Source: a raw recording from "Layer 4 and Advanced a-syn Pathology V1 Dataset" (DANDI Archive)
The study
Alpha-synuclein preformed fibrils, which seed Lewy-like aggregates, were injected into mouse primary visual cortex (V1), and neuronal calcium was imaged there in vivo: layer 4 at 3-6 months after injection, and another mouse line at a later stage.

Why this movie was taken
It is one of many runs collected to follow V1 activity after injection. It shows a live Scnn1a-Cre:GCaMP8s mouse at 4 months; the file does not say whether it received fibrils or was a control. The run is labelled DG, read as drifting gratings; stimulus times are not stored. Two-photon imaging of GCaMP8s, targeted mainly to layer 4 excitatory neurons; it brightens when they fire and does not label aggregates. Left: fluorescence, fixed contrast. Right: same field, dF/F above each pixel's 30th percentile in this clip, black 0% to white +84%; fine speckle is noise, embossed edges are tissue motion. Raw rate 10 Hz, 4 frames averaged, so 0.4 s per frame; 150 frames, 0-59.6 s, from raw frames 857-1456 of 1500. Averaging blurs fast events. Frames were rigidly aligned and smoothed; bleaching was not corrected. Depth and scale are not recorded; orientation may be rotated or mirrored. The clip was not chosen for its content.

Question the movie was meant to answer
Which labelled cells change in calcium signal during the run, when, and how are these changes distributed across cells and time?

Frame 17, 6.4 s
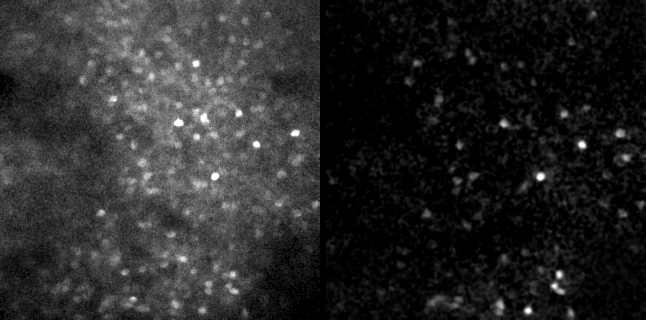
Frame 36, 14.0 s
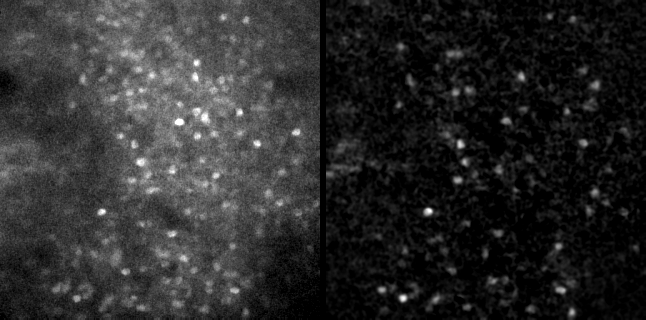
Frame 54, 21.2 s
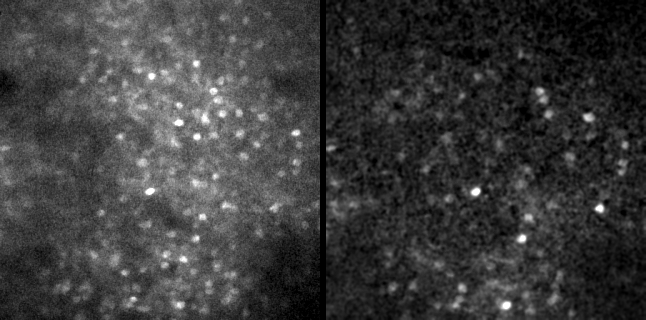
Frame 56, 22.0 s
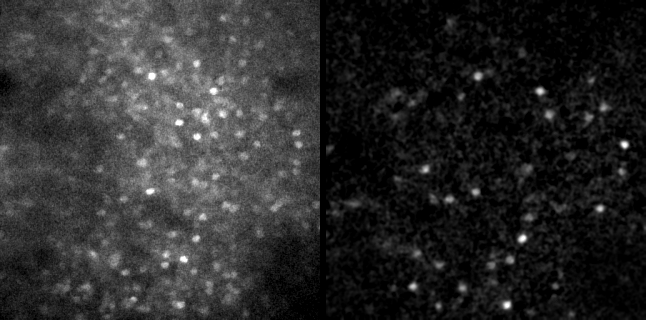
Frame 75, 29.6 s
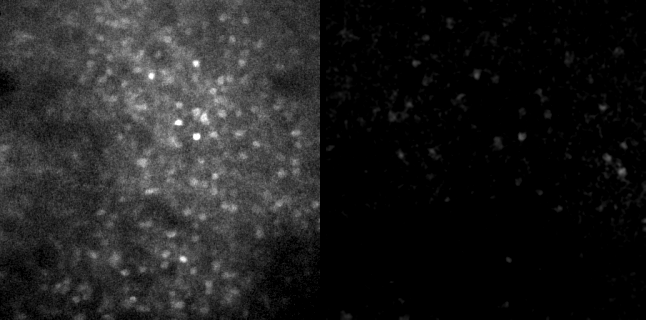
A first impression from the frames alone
The late active group repeats part of the early one. Seen by matching positions across the sheets: the mid-field and edge cells strong at 57.2-57.6 s are the cells raised at 6.4 and 10.0 s, and both return at 45.6-46.0 s. The dim-side cell is raised at 0.0-14.0, 44.0-46.0 and 54.4-59.6 s. The weaker soma is raised at 10.0-14.0, about 46 and 56-59.6 s. These cells are little raised as a set between about 16 and 40 s. The notes describe a rotating minority and recurrence of two dim-side cells, but not a returning group. Inference: a repeated grating direction, a returning brain state, or a loosely coupled assembly could produce it. Membership is partial: the other cells strong at 6.4 s do not return, and with many cells some coincidences are expected.

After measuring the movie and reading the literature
A cell group switches off, then returns
In one 60-second clip of mouse visual cortex, 25 of 33 neurons that were active early and then fell quiet became active again at the end, mostly brightening on a roughly four-second beat that probably reflects the visual stimulus, but what silenced and restored them is unknown.

First, what cannot be tested: there is no stimulus log, running, pupil or gaze record, and only 60 of 150 s are available. The cause stays inferred.

What is seen. The reader matched positions correctly. Four of four named neurons are single fixed somata, active in the first 15 s, nearly silent from 17 to 32 s and active again late. All four exceed 20% dF/F in 9 of 15 four-second intervals, the first four and the last five, and in none of the six between. Lateral motion, neuropil glow, averaging and baseline choice do not produce this fall and rise.

They belong to a wider, partial pattern. Using separate baselines for the fall and the return, 25 of 33 early-high cells return, where surrogates give 12-14. The evidence is not uniformly strong: the fraction returning and the out-and-back score reach p 0.04 and 0.025 against circular shifts, but only 0.10 and 0.06 against phase-randomised traces. Strong early cells also fail to return. A second set of 32 cells is raised only in the gap.

What the stills did not show is a clock. In this clip 51 of 244 cells lock at 4.0 s, the best of 57 periods. It is also the best period in three of four other grating runs, second in the fourth, and rank 31 in the single spontaneous run, from another mouse. I infer the grating trial. Against a continuous clock, neuropil locking is not significant in the gap or late.

Interpretation. The four cells are raised in too many consecutive intervals for a response to one direction, and a fixed 32 s cycle fails because 57.2 s maps to the silent 25.2 s. I favour, at about 55%, a repeated drive whose responding subset is set by something slower: state, gaze or a change of stimulus condition. The reader's 'returning brain state' is thus one of three open options, 'repeated direction' is insufficient alone, and an internal assembly is possible. An axial shift is not fully excluded (about 8%): image structure outside somata also changes around 25 s, but quiet cells hardly step and the timing is staggered.

The return is clear in only one of five other movies, borderline in another, and absent in this mouse's two other runs. A fibril link cannot be tested.

The record does not report it and no paper was found. The nearest opened paper describes opposing active and inactivated sets under gratings in layer 2/3; left as new is only a single slow alternation in a mainly layer-4 recording. This is real but ordinary.

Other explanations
1. Fixed 8 x 4 s direction cycle as the full account: ~12%. FOR: detrended similarity peaks at lag 32 s in 339, 9013 and 9033, close second in 340. AGAINST: 57.2 s maps back to 25.2 s, when the group is silent; the quiet 16-32 s does not recur at 48-60 s. Test chosen after seeing the data. It may contribute.
2. Intrinsic assembly independent of stimulus: ~13%. FOR: correlation survives detrending. AGAINST: 4 s locking.
3. Chance alignment of slow traces as the source of the population return: ~12%. FOR: the phase-randomised results (p 0.06-0.10) and one cycle only. AGAINST: number of returning cells, p=0.003. It does not undo what the four cells do.
4. Axial shift out and back: ~8%. FOR: non-soma structure components follow soma ones (r 0.98, 0.93), non-soma structure is most different around 25 s, and the baseline changes of cells into and out of the gap are opposed (r -0.69). Real activity and its neuropil could do all three. AGAINST: mean steps 0.04 in quiet cells, 0.16 in active ones; texture around quiet cells correlates 0.95-0.97 across epochs, 0.98 within; drop times 6-20 s and return times 33-55 s are staggered. No z-stack to settle it.
5. Fibril pathology: untestable; injection status not stored.

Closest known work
NEAREST: PMC11015011 (passages opened): under drifting gratings, mouse V1 ensembles combine a co-active set with a specifically inactivated set. Same: opposing sets, gratings, recurrence. Differs: layer 2/3, known stimulus times, ensembles follow orientation. Left as new here: only that two opposing sets in a mainly layer-4 recording each hold for about 15-20 s across several 4 s intervals, in one clip.
PMC8376248 (opened): recurring ensembles tested against circular shifts, spontaneous and grating-evoked; layer 2/3, over weeks.
PMC9481246 (opened): similarity of responses to repeats depends on pupil and running; electrophysiology, movies.
PMC5030095 (opened): layer-4 excitatory cells are locomotion-modulated, 17% context-dependent; no returning group in the passages read.
PMC4534383 (opened): multiplicative gain plus an additive offset differing between cells, including awake mouse V1.
PMC8643497 (opened): fibril-seeded mice, more activity and whisking-related correlation in S1 layer 2/3; not V1 or layer 4.
PMC9534749 (search abstract only): saccades evoke distinct V1 patterns; relevant to gaze.

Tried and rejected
PROCESSING. Rigid alignment: residual under 0.5 px. Neuropil: subtraction leaves traces nearly unchanged. Averaging 4 raw frames gives 0.4 s bins; it cannot make a 17-32 s silence, but a fast rhythm (e.g. near 2.25 or 2.75 Hz) could alias to 4 s. That cannot be checked without raw frames; agreement at 4.0 s across mice makes it unlikely. The 30th-percentile baseline cannot create the return, since the left-panel traces show it for 3 of 4 cells (the mid cell is clipped). Excerpting shows one slow cycle of a 150 s run, so recurrence beyond it is unseen. Bleaching would not give a fall and rise.
ANALYSIS. The group-peak and per-trial listing in a check was void (units error), redone in a check. Early tests shared one baseline between drop and return and kept duplicate ROIs; a check corrects both. The split-baseline correlation, 0.553, only just exceeds its 99% limit of 0.55.
A shared stimulus order with run 340 (trial similarity r 0.47, best of 13 alignments) was dropped: finer alignment peaks at -14 s, not zero. 9033 did not match. Field matching failed. Spatial clustering is at most marginal (nearest neighbour 25.6 px, null 5% 26.0).

